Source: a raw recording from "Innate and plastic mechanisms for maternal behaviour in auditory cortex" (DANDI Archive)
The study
The authors imaged calcium in excitatory or inhibitory neurons of the auditory cortex of female mice while playing pure tones, recorded pup distress calls, and calls morphed to be faster or slower. They ask how much of the cortex's sensitivity to pup calls is innate, and how experience with pups and oxytocin shape it. Virgin females can learn to retrieve pups while co-housed with a mother and litter.

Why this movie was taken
It is one of many recordings, made to compare responses before and after co-housing. Mouse NV28 (C57BL/6) is a pup-naive virgin at baseline. Tempo-morphed pup calls (changed interval between syllables) were played; the session name suggests call p26, listed as prototypical. Sound times are not stored. Two-photon imaging in vivo of a calcium indicator (type not recorded) in inhibitory neurons; a cell brightens as calcium rises with firing. One grey panel, scale not recorded. About 3.9 frames per s; clip 0 to 58.11 s, 228 frames, an excerpt from raw frames 1282-1515 of 2020. Each frame is a 7-frame (1.8 s) running mean, smoothed by 1.3 px, so brief events are blurred; fine flickering grain is photon noise. Fixed contrast; motion and bleaching not corrected. The picture may be rotated or mirrored.

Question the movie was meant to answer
Do inhibitory neurons in the auditory cortex of a pup-naive female change their calcium signal while pup calls of different tempo are played, and if so which cells and when?

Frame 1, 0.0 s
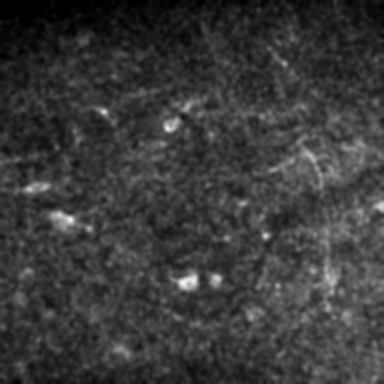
Inhibitory neurons of the auditory cortex, which normally make up only about a fifth of cortical neurons, release GABA onto excitatory cells and onto each other, and so help set how strongly and how precisely in time the cortex responds to sound. Thalamic and local excitatory input depolarises them. When they spike, voltage-gated channels admit calcium, which the indicator binds and reports as brightness that outlasts the spikes. The experiment asks whether these cells, in a female without pup experience, already respond to pup calls and care about the interval between syllables.

At the start, labelled cells are sparse, as expected for an inhibitory population. A few somata stand out: two close neighbours low in the field, an elongated pair near one edge, and a ring-shaped cell whose dark centre probably marks a nucleus that excludes indicator. Thin processes, probably dendrites, run through the tissue, including a curved one and a long one that meets a faint swelling, perhaps a dim soma. The surrounding neuropil glows weakly and unevenly.

One frame cannot separate high calcium from strong indicator expression, so the bright somata are not necessarily firing, and the dim ones may be quiet, weakly labelled or out of focus. This frame is the reference for later changes.

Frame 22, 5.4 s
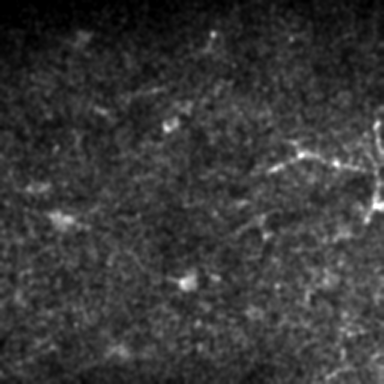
An inhibitory neuron at the edge of the field has probably fired a burst, carrying calcium into its dendrites. Its soma was already visible, but between about 3.6 and 4.6 s the soma and several branches brighten together, and they are brighter still at 5.4 s. A likely cause is back-propagating spikes opening voltage-gated channels along the dendrites, perhaps with local synaptic calcium entry. The long branch is beaded, as many interneuron dendrites are. One stretch of it was faintly visible at 0 s, so part of the process noted then probably belongs to this cell; the curved limb beside it faded within about a second.

The response is not shared: the ring-shaped cell changes little, while the smaller of the two close neighbours and the elongated pair dim, perhaps as calcium is cleared. A small focus shift could contribute, since other fine processes also appear or vanish. Without sound times, a call response cannot be told from spontaneous firing.

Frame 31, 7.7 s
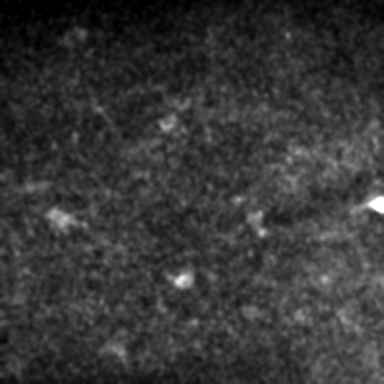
The edge neuron's soma now outshines its dendrites, but the brain has slid, so this is not clear evidence of more firing. From about 6.1 s its beaded branches fade, and by 7.7 s they are nearly lost, while the soma enlarges to a saturated spindle with a different process pointing into the field. Over the same period cells across the field shift together by roughly 1% of its width, in the direction that carries more of this soma in from the border. Calcium can clear faster from thin dendrites than from a soma, because they have more membrane per volume for pumps to work across. That would not reveal a new process, nor explain why fine processes of other cells vanish together as the neuropil near this cell turns hazier, so the plane has probably changed depth as well.

The branches brightened before this slide, while other cells held their positions, so a burst remains the better reading of the rise at 5.4 s. How quickly its calcium fell is now uncertain.

The brightest soma low in the field stays bright and the ring-shaped cell shows its dark centre again, so no shared calcium rise is evident among the inhibitory cells.

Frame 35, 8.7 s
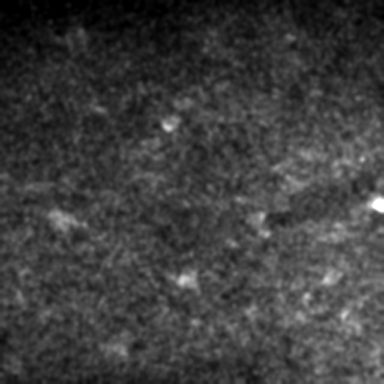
The tissue is probably still moving through the focal plane as the sideways slide reverses, so the inhibitory neurons are being cut at a new depth rather than clearly changing their firing. The edge neuron's soma narrows and loses the process that appeared by 7.7 s, while the brightest soma low in the field dims and turns more triangular. Over the same second, a small spot in the neuropil on the edge neuron's side grows into a compact, soma-sized body, and puncta appear near it, probably dendrites or boutons.

A dark band between the edge neuron and a dimmer cell also becomes clearer. It may be a blood vessel, whose plasma and red cells carry no indicator, and its clearer outline fits a depth change better than firing does.

The newly visible body is still the best candidate for a local calcium rise, since it brightens steadily from about 8.2 s, but its change of outline argues for caution. The elongated cell across the field barely changes, so the somata share no rise. The neuropil, however, has begun to brighten on both sides of the field, which could be a shared rise in labelled axons and dendrites or another effect of the new depth.

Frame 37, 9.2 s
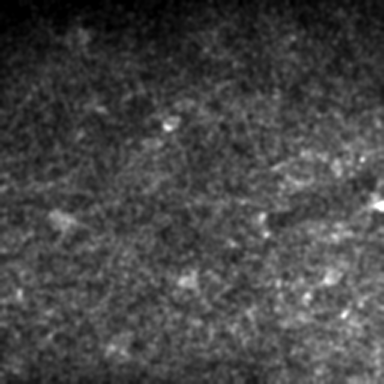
The labelled neuropil is brightening across the whole field, and is now about a quarter brighter than in the first seconds. Neuropil signal pools many axons and dendrites, so a shared calcium rise in inhibitory processes is possible, driven by sound or by arousal around the movement. But the inhibitory neurons are still probably being cut at a shifting depth, which could bring denser neuropil into focus, and no soma shows a clear new burst.

The edge neuron's bright profile shrinks toward the border of the field and gains a dim lobe on one side, while the dimmer cell at the end of the presumed vessel loses its hazy body and resolves into two compact spots. These may be parts of one cell or two separate processes. Firing alone would brighten a cell without redrawing its outline this way.

The soma-sized body that was the best candidate for a calcium rise has levelled off and looks slightly broader. Two puncta near it sharpen and brighten, most clearly a short rod that could be a dendrite segment or bouton.

The brightest soma low in the field keeps dimming while the ring-shaped cell holds steady with a clearer dark centre, so the somata do not share the neuropil's rise.

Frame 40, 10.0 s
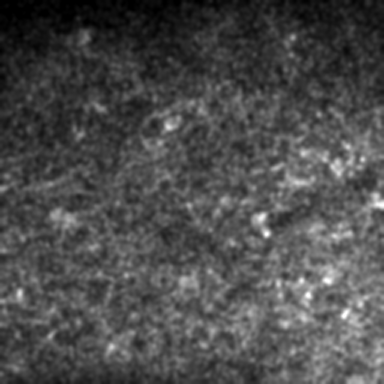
The neuropil's rise is now the largest change in the field, more than a third above the first seconds, while the inhibitory somata still go separate ways. Axons and dendrites of many labelled cells may be gaining calcium together, but the plane is probably still changing, so denser neuropil coming into focus cannot be excluded.

The dimmer cell at the end of the presumed vessel is the best candidate for a calcium rise in a soma. Its two spots brighten and join into one lobed profile by 9.7 s, then hold, which favours parts of one cell over two separate processes. Firing could brighten it, but part of the gain follows the surrounding neuropil, and the new lobe beside the upper spot also fits more of the soma entering focus.

The soma-sized body weakens as a candidate: its outline breaks up, leaving a compact bright spot in fainter haze, while nearby puncta sharpen, as expected if the plane leaves a soma and meets thin processes. Beside the ring-shaped cell, a round dark hollow gains a faint rim, perhaps an unlabelled soma outlined by labelled neuropil.

The edge neuron and the brightest soma low in the field keep fading. These opposite changes argue against a response shared by the somata, and nothing can be tied to a call.

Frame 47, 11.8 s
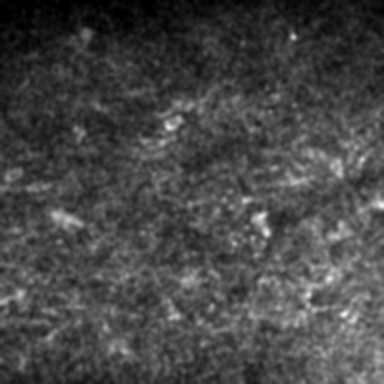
The neuropil across the field reaches its brightest at about 10.5 s, nearly 40% above the first seconds, and then begins to decline. A rise and fall over a few seconds suits shared calcium entry into labelled axons and dendrites, which in visual cortex fluctuate together over at least 200 micrometres even without a stimulus (PMC5519560). It also follows a brain movement, and the inhibitory neurons are still probably sampled at a changed depth, so focus may contribute.

The cell at the end of the presumed vessel stays bright rather than decaying, while its two lobes fill in to one wedge by about 10.8 s. That supports a single cell and weakens it as a calcium candidate: the level is steady while the outline changes. Around it a cluster of fine puncta emerges by 11.3 s, perhaps boutons or cut dendrites.

The soma-sized body's remaining bright spot fades, and beside it separate puncta give way to a thin, branched process. This fits a plane passing along a neurite better than calcium spreading through it.

The elongated cell across the field brightens and sharpens into a spindle, while the brightest soma low in the field sinks into haze. The somata therefore show no shared response, although the neuropil may.

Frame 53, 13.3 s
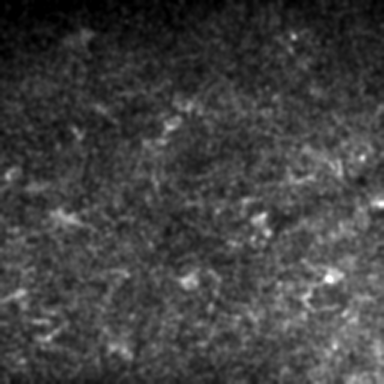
Two inhibitory neurons brighten one after the other, and the second is now the best candidate for firing, though the plane is probably still shifting. A rounded soma low in the field emerges from faint haze between about 11.8 and 12.5 s, then dims slightly. It lies where the brightest, later triangular, soma had faded, so it is almost certainly the same cell coming back rather than a new one switching on. As it levels off, a spot at the end of the thin branched process brightens from about 12.5 s into the brightest part of a soma-like body, still rising at 13.3 s. The branch now appears to run into this body, so it is probably one of its dendrites.

Calcium entry during spiking could explain the rise, but the branch itself hardly brightens, and the body gains outline as well as intensity, which suits a soma entering focus. Meanwhile the neuropil keeps declining toward its earlier level, the ring-shaped cell dims and the puncta around the cell by the presumed vessel thin out. These opposite changes favour a depth shift over a shared response, and the staggered rises cannot be tied to a call.

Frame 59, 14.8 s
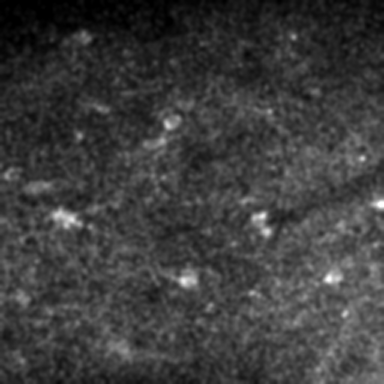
The inhibitory neurons are probably being cut at yet another depth, and the cell that was the best candidate for firing at 13.3 s now looks less convincing. Its soma stays bright until about 14.3 s and then dims slightly, while its branched dendrite fades from about 13.8 s and is almost gone by 14.3 s. Faster calcium clearance in thin dendrites could produce that order, but fine processes of other cells disappear over the same second, which favours loss of focus.

The presumed vessel's dark band lengthens and sharpens, the cell at its end loses its surrounding puncta and separates again into two lobes, and the ring-shaped cell regains a full rim. The vessel and these two cells looked much like this around 9 to 10 s, so the tissue may be returning toward that depth.

The elongated cell across the field brightens from about 14.3 s, becoming lobed, and the rounded soma low in the field recovers after a brief dip and gains a thin process. Either may be firing, but their changed outlines keep refocusing likelier.

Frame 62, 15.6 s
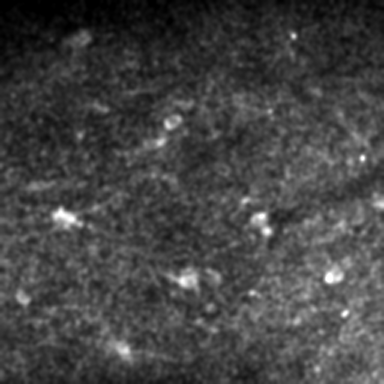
Several inhibitory neurons brighten over the same second, together with the neuropil, but some or all of this may be tissue coming into focus rather than shared firing. The elongated cell across the field keeps rising and is now close to saturated. The soma near the edge neuron, probably the 13.3 s candidate, recovers and resolves into a very bright spot beside a rounded lobe. A hazy patch at the bottom of the field gains a bright core by 15.4 s. The neuropil regains about a tenth of its earlier level on both sides of the field.

Shared excitatory drive could raise calcium in all of these. However, small puncta sharpen far apart, and a faint crescent appears beside the rounded soma low in the field, where the smaller of the two close neighbours stood at 0 s, so that cell is probably returning to the plane. The edge neuron meanwhile fades. A tilt or depth shift explains this mixture more simply, without excluding a shared rise.

The soma near the edge neuron is still worth checking, because its bright spot gains more than its lobe. The frame averaging would turn even an abrupt rise into a ramp, so onset times, and any link to a call, remain unknown.

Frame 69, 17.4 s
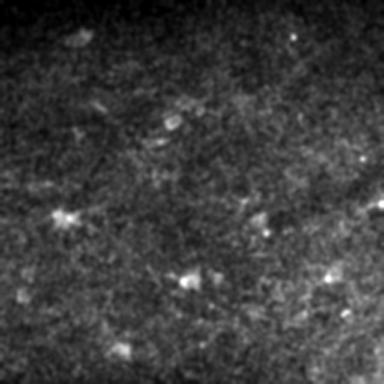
Several inhibitory neurons and the neuropil reach a common peak at about 16 to 16.6 s and then fall, the clearest shared change among the somata so far. The elongated cell, the rounded soma low in the field and its smaller neighbour, the patch at the bottom, and a small cell near the margin all peak within less than a second, and the neuropil is back near its 14.8 s level by 17.4 s. A brief shared drive, followed by calcium clearance, would look like this. So would a short excursion in depth, and the puncta around the cell by the presumed vessel reappear much as at 11.5 s, so the cause stays open.

The soma near the edge neuron loses signal over about 1.5 s: its rounded lobe fades while keeping its outline until about 16.9 s, with a darker centre that may be the nucleus. Its bright spot outlasts the lobe and may be a dendrite base or dense indicator rather than the most active part.

Other changes look more like refocusing. The cell by the presumed vessel fades mainly after 17.2 s, its larger lobe more than its smaller one, and the elongated cell splits into two lobes as it dims. Meanwhile the edge neuron brightens and by 17.2 s shows a process into the field again, so not every cell takes part.

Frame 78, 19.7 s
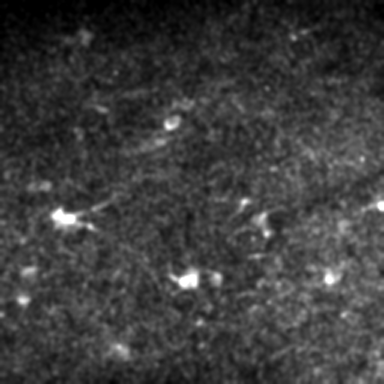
The elongated inhibitory neuron across the field is now the best candidate for firing, although the tissue is probably still changing depth. Its soma keeps much the same two-lobed outline as at 17.4 s but brightens from about 18.9 s to near saturation by 19.5 s, while a long thin process and a shorter one on the same side appear with it. Spikes invading the dendrites could raise calcium throughout the cell. However, the rounded soma low in the field and its neighbour also brighten, a hooked process sharpens, and thin processes emerge near the cell by the presumed vessel, so shared refocusing remains likely.

Opposite changes again argue against a common response: the body at the bottom of the field dims by about 18.4 s. The soma near the edge neuron regains signal until about 18.4 s, then loses its lobe again while its bright spot persists. That rebound weakens the simple calcium-clearance reading at 17.4 s; renewed firing or a returning focal plane could produce it.

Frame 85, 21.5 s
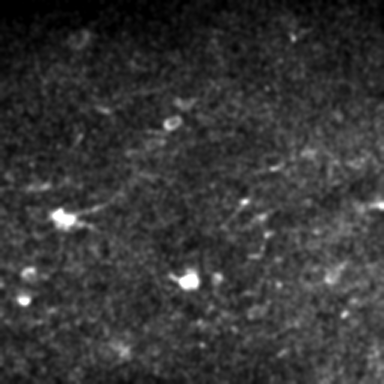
At least seven labelled structures peak together around 20 to 21.5 s, the widest coordinated rise of cells so far, though a shift in focus cannot be excluded. The ring-shaped cell and the smaller neighbour of the rounded soma peak near 20.2 s, one margin cell and the small spot beside the cell by the presumed vessel near 20.5 s, and the elongated cell, the rounded soma and the other margin cell by 21.2 to 21.5 s. The tissue holds its sideways position and the neuropil dims, so this is neither a slide nor a general brightening. Shared drive to a subset of inhibitory neurons could do it. The elongated cell is now so close to saturation, with its longer process still visible, that its true change is partly hidden.

Other cells change the opposite way. The soma near the edge neuron loses its bright spot, mostly after 20.5 s, leaving a fainter wedge that tapers into a process, and the cell by the vessel shrinks to fragments as a thin neurite appears below it. Calcium clearance could dim both, but the new outlines suit loss of focus, so some cells may have entered the plane as others left it.

One margin cell shows a rim around a dark centre, and the ring-shaped cell's own centre clears as it dims after its peak. The rise is shared by many cells but not by all.

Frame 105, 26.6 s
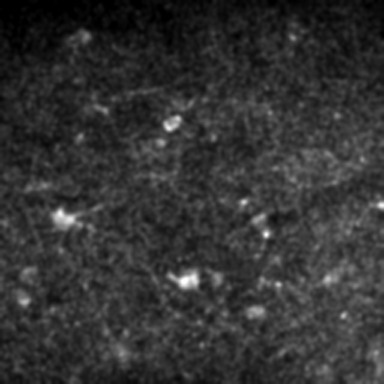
Calcium is probably falling in several inhibitory neurons that peaked together before 21.5 s. The elongated cell across the field, the rounded soma low in the field and the two small cells near the margin dim together, mostly between 22.3 and 24.8 s. The elongated soma stays lobed and keeps its two process stumps, and the rounded soma dims while its short process stays sharp. Loss of focus should blur those processes too, and fine structure elsewhere is unusually steady, so pumps and exchangers removing calcium after firing explain this better than earlier fades. It also makes dense indicator alone a weaker explanation for the elongated cell's brightness at 21.5 s.

The fall is not smooth. The rounded soma's smaller neighbour and the margin cells rebound briefly near 25 s, most clearly the neighbour, and the ring-shaped cell brightens by about a third to a peak near 26 s. Renewed firing in some cells could do this, but depth is not fully stable: a thin curved neurite appears between the two large cells by 24.1 s, and a compact body below them sharpens by 24.8 s and peaks about a second later. Whether a call drove the earlier activity remains unknown.

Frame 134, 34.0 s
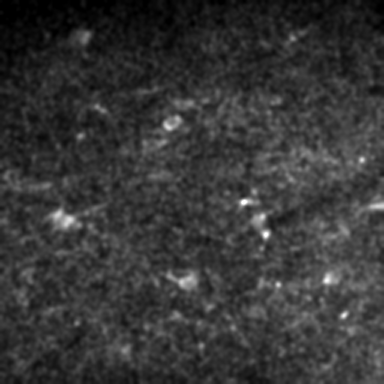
The inhibitory neurons now split into a fading group and a recovering one, which suits a slow depth or tilt change better than a shared response. The elongated cell across the field and the rounded soma low in the field end dimmer, and the two small cells near the margin sink almost into the neuropil. Both large cells partly recover near 31 s before dimming again. This weakens the simple clearance reading at 26.6 s: common indicators usually decay within seconds, so a fade this long and uneven needs slowly falling firing or loss of focus.

The strongest rise is in the small spot beside the cell by the presumed vessel. From about 29.5 s it climbs steadily, more than doubling by 34 s, and gains a short tail, as expected if calcium builds up in a bouton or dendrite. The neighbouring cell dims until about 29 to 30 s, then brightens as its lobes join, and the soma near the edge neuron brightens too. Locally increased firing could raise all three, but the vessel's dark band clears over the same period and the edge neuron thins to a spindle, so refocusing is likelier. Any link to a call remains unknown.

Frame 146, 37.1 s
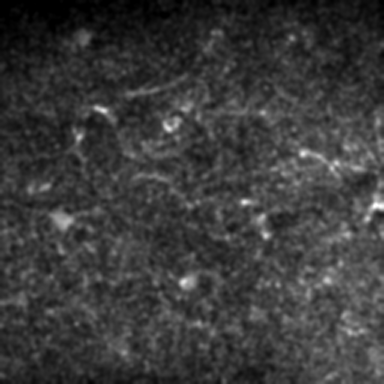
The edge neuron brightens together with its dendrites, as at 5.4 s, but the inhibitory neurons are probably also being cut at a different depth. From about 35.6 s its soma gains limbs on both sides, and a forked, beaded branch near it strengthens until about 37.1 s. The beads lie where those of the 5.4 s branch lay, and that branch was joined to this soma, so this is probably the same dendrite. A second burst could carry calcium into it. But thin neurites also emerge beside the ring-shaped cell, around a dark hollow and between the two large cells, which did not happen at 5.4 s. So many separate dendrites are unlikely to fill with calcium together while several somata fade, unless all share a drive; the neuropil does brighten slightly, by less than a tenth.

The elongated cell across the field brightens by almost half by about 35.6 s, then loses a lobe and dims after 36.1 s. The rounded soma loses its process by 36.1 s, and the soma near the edge neuron breaks into puncta. Calcium clearance could add to these fades, but the vessel's band also breaks into dark pockets, so none is a clear call response.

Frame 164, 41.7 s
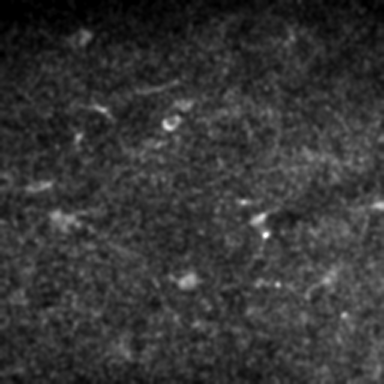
The inhibitory neurons' dendrites drop out of view, probably because the tissue shifts. The edge neuron's forked branch dims from about 37.4 s and breaks up by about 39.6 s, and the curved neurite between the two large cells disappears between about 38.6 and 39.6 s. At 39.4 s structures across the field soften together, as they would if the brain moved within the averaging window. The loss of unrelated dendrites together favours a depth change here over calcium clearance alone.

The neuropil stays about a tenth above its 33 s level on both sides of the field until about 40.4 s, then falls back by 41.7 s. A modest shared calcium rise in labelled processes could underlie this, or the changed depth.

The cell by the presumed vessel is now the best candidate for firing in a soma. From about 40.2 s its upper lobe fills to a wedge and its lower lobe becomes a bright spot, still bright at 41.7 s. Spiking could raise calcium in both, but a fine process appears along the vessel and another below the spot, so refocusing may suffice.

The soma near the edge neuron regains a body with a curved process, the ring-shaped cell's rim looks more complete, and the elongated cell across the field grows diffuse and dimmer, so the somata show no shared response.

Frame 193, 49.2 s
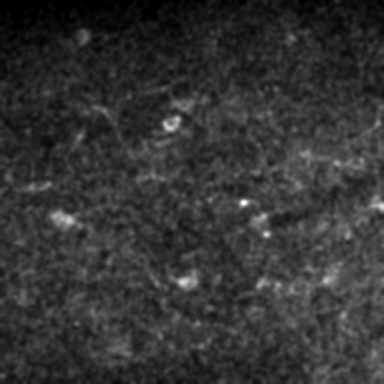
The cell by the presumed vessel loses signal soon after 41.7 s, as it might if pumps were clearing calcium after firing, but its profile is probably also leaving focus. By 43.0 s its upper lobe thins and fine processes extend from opposite sides. By 44.3 s these are nearly gone, leaving a pale lobe that barely recovers, while its lower spot persists, dimmer. The curved process of the soma near the edge neuron disappears over the same interval, weakening the firing reading at 41.7 s.

A small spot beside this cell, away from the vessel, fades by 46.6 s, then rebounds by 47.9 s and is brighter still at 49.2 s, with little change in shape. Local calcium entry into a bouton or dendrite is possible, but so little structure cannot exclude refocusing.

The elongated cell across the field becomes more compact and brighter late. By 49.2 s a beaded neurite above the vessel and another near the ring-shaped cell also emerge, so depth is probably still changing. The ring-shaped cell holds steady, and no shared response is evident.

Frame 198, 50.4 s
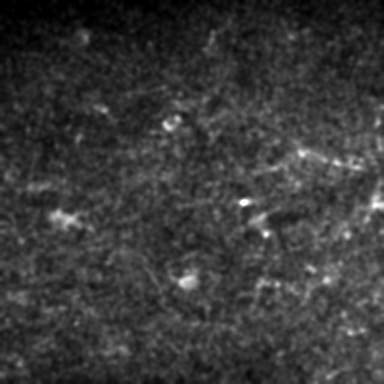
The edge neuron probably fires again, carrying calcium into its dendrites. Its soma brightens and extends limbs along the border of the field while the beaded neurite above the presumed vessel strengthens, both rising from about 48.9 s to a peak near 50.2 s. The gap between them is dark now, but the neurite's beads lie where those of the branch joined to this soma at 5.4 s lay, so it is very probably the same dendrite. Back-propagating spikes would brighten soma and dendrite in step like this.

The far side of the field barely changes, which argues against a large depth shift, although a tilt confined to this side could still contribute. The soma near the edge neuron loses its haze and leaves a compact spot, as a separate short rod sharpens beside it from about 49.9 s, which suits refocusing. The neuropil also brightens, by roughly a tenth and most strongly around this neuron, as expected if other labelled processes there are active too.

The elongated cell across the field becomes spikier, and neurites near the ring-shaped cell fade. The small spot beside the cell by the vessel lengthens as it brightens, weakening the case for purely local calcium entry at 49.2 s. No response shared by the somata is evident, and no call time is known.

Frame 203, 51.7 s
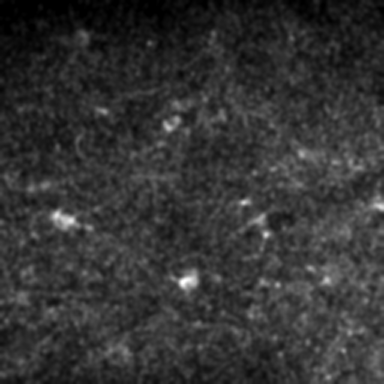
The edge neuron's calcium is probably falling after its rise at 50.4 s, although the plane of section has probably shifted too. Its limbs disappear and its beaded dendrite above the presumed vessel fades with them from about 50.9 s, leaving mostly scattered puncta by 51.7 s, as expected when pumps clear calcium from one cell's soma and dendrite. The neuropil also returns to its earlier level. But the vessel's dark band shortens into a rounded pocket and its descending arm disappears, which firing would not cause.

The small spot beside the cell by the vessel stays bright until about 50.9 s, then fades quickly. Calcium leaving a bouton or dendrite would look like this, but that cell meanwhile gains thin processes on its far side and below its lower spot, so refocusing competes.

The elongated cell across the field becomes more compact and brighter, and the rounded soma low in the field also brightens. Both could be firing, yet the ring-shaped cell dims, so no response shared across the somata is evident.

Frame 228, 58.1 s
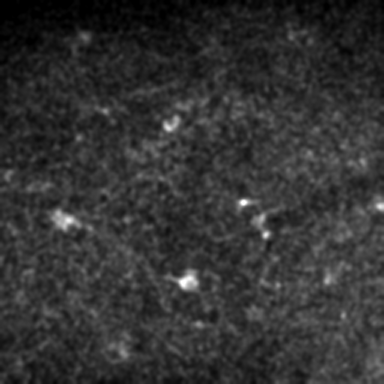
The small labelled structure beside the cell by the presumed vessel is the best candidate for local calcium entry as the clip ends, although the inhibitory neurons are probably still changing depth. Its spot gives way to a faint, branched profile by 53.8 s and returns by about 54.8 s. It then stalls and dips slightly near 56.5 s before rising steeply to 58.1 s and gaining a short tail. A bouton or dendrite receiving calcium in two steps is possible, but the changed outline and its earlier rebound around 48 s also suit a plane that drifts back and forth.

The neighbouring cell's lower spot brightens too, yet its upper lobe stays pale and swaps its lower processes for one along the vessel, whose dark pocket becomes less distinct. That favours refocusing.

The elongated cell across the field dims and turns diffuse by about 56 s, while the rounded soma dips briefly and recovers. The ring-shaped cell's rim opens to a crescent. The edge neuron's beaded dendrite does not return and the neuropil stays at its low level, so no population-wide response appears. Without sound times, tuning to call tempo remains unresolved.

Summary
Inhibitory neurons receive thalamic and local excitation, spike, and release GABA that limits and times cortical responses to sound. Spikes admit calcium, which the indicator reports until the cell clears it. Here a sparse set of labelled neurons changed through a mixture of tissue movement and probable calcium signals. Between about 6 and 8 s the brain slid sideways by about 1% of the field and partly returned, and outlines changed across the field. The neuropil then brightened everywhere, peaking nearly 40% above its starting level at 10.5 s, with smaller rises near 16, 37 to 40 and 50 s. The edge neuron's soma and one beaded dendrite brightened in step at about 5.4, 37 and 50.4 s. The bright soma low in the field sank by 10 s and returned from 12.5 s; its small neighbour returned by 16 s. Several somata peaked together near 16 s, and at least seven labelled structures at 20 to 21.5 s; four somata then dimmed together, mostly from 22.3 to 24.8 s. Other cells faded meanwhile, so no response included every cell.

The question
This movie does not answer whether these neurons respond to pup calls or to their tempo, because sound times are missing and one excerpt cannot compare tempos. It does suggest that calcium changed. The best candidate is the edge neuron at 5.4 and 50.4 s, when its soma and dendrite rose together while the far field stayed steady; at 37 s unrelated neurites appeared too, so depth is likelier to contribute. Next come the elongated cell and its companions, bright from 19.5 to 21.5 s and dimmer by 26.6 s, and the small structure by the presumed vessel around 34, 50 and 58 s. Axial movement of a few micrometres can dim one structure and brighten another during locomotion (PMC7318612), so none is proven. Averaging over 1.8 s could also hide brief responses.

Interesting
1. The edge neuron's soma and dendrite brightened three times. Repeated bursts are likely at 5.4 and 50.4 s; confidence is moderate. A calcium-independent second fluorophore would separate firing from depth, and sound times would test for a call response.

2. The neuropil rose and fell across the whole field. Neuropil signals are coherent over at least 200 micrometres in visual cortex, even independently of stimuli (PMC5519560). In another pup-naive female of this dataset, neuropil surged by a quarter to a half roughly every 10 s while somata kept their outlines, so such surges need no loss of focus. Here the largest followed a movement, so sound, arousal and depth all remain possible. Confidence that it occurred is high, in its cause low. Sound times with movement and pupil tracking would separate these.

3. One labelled cell lies against the presumed vessel and sends a process along it, seen around 41 to 43 s and at 58.1 s. It might influence blood flow, as activating somatostatin or nNOS interneurons can (PMC7174996). Its position is fairly clear, its function a guess. A plasma dye, subtype staining, and vessel diameter measured during selective stimulation would test this.

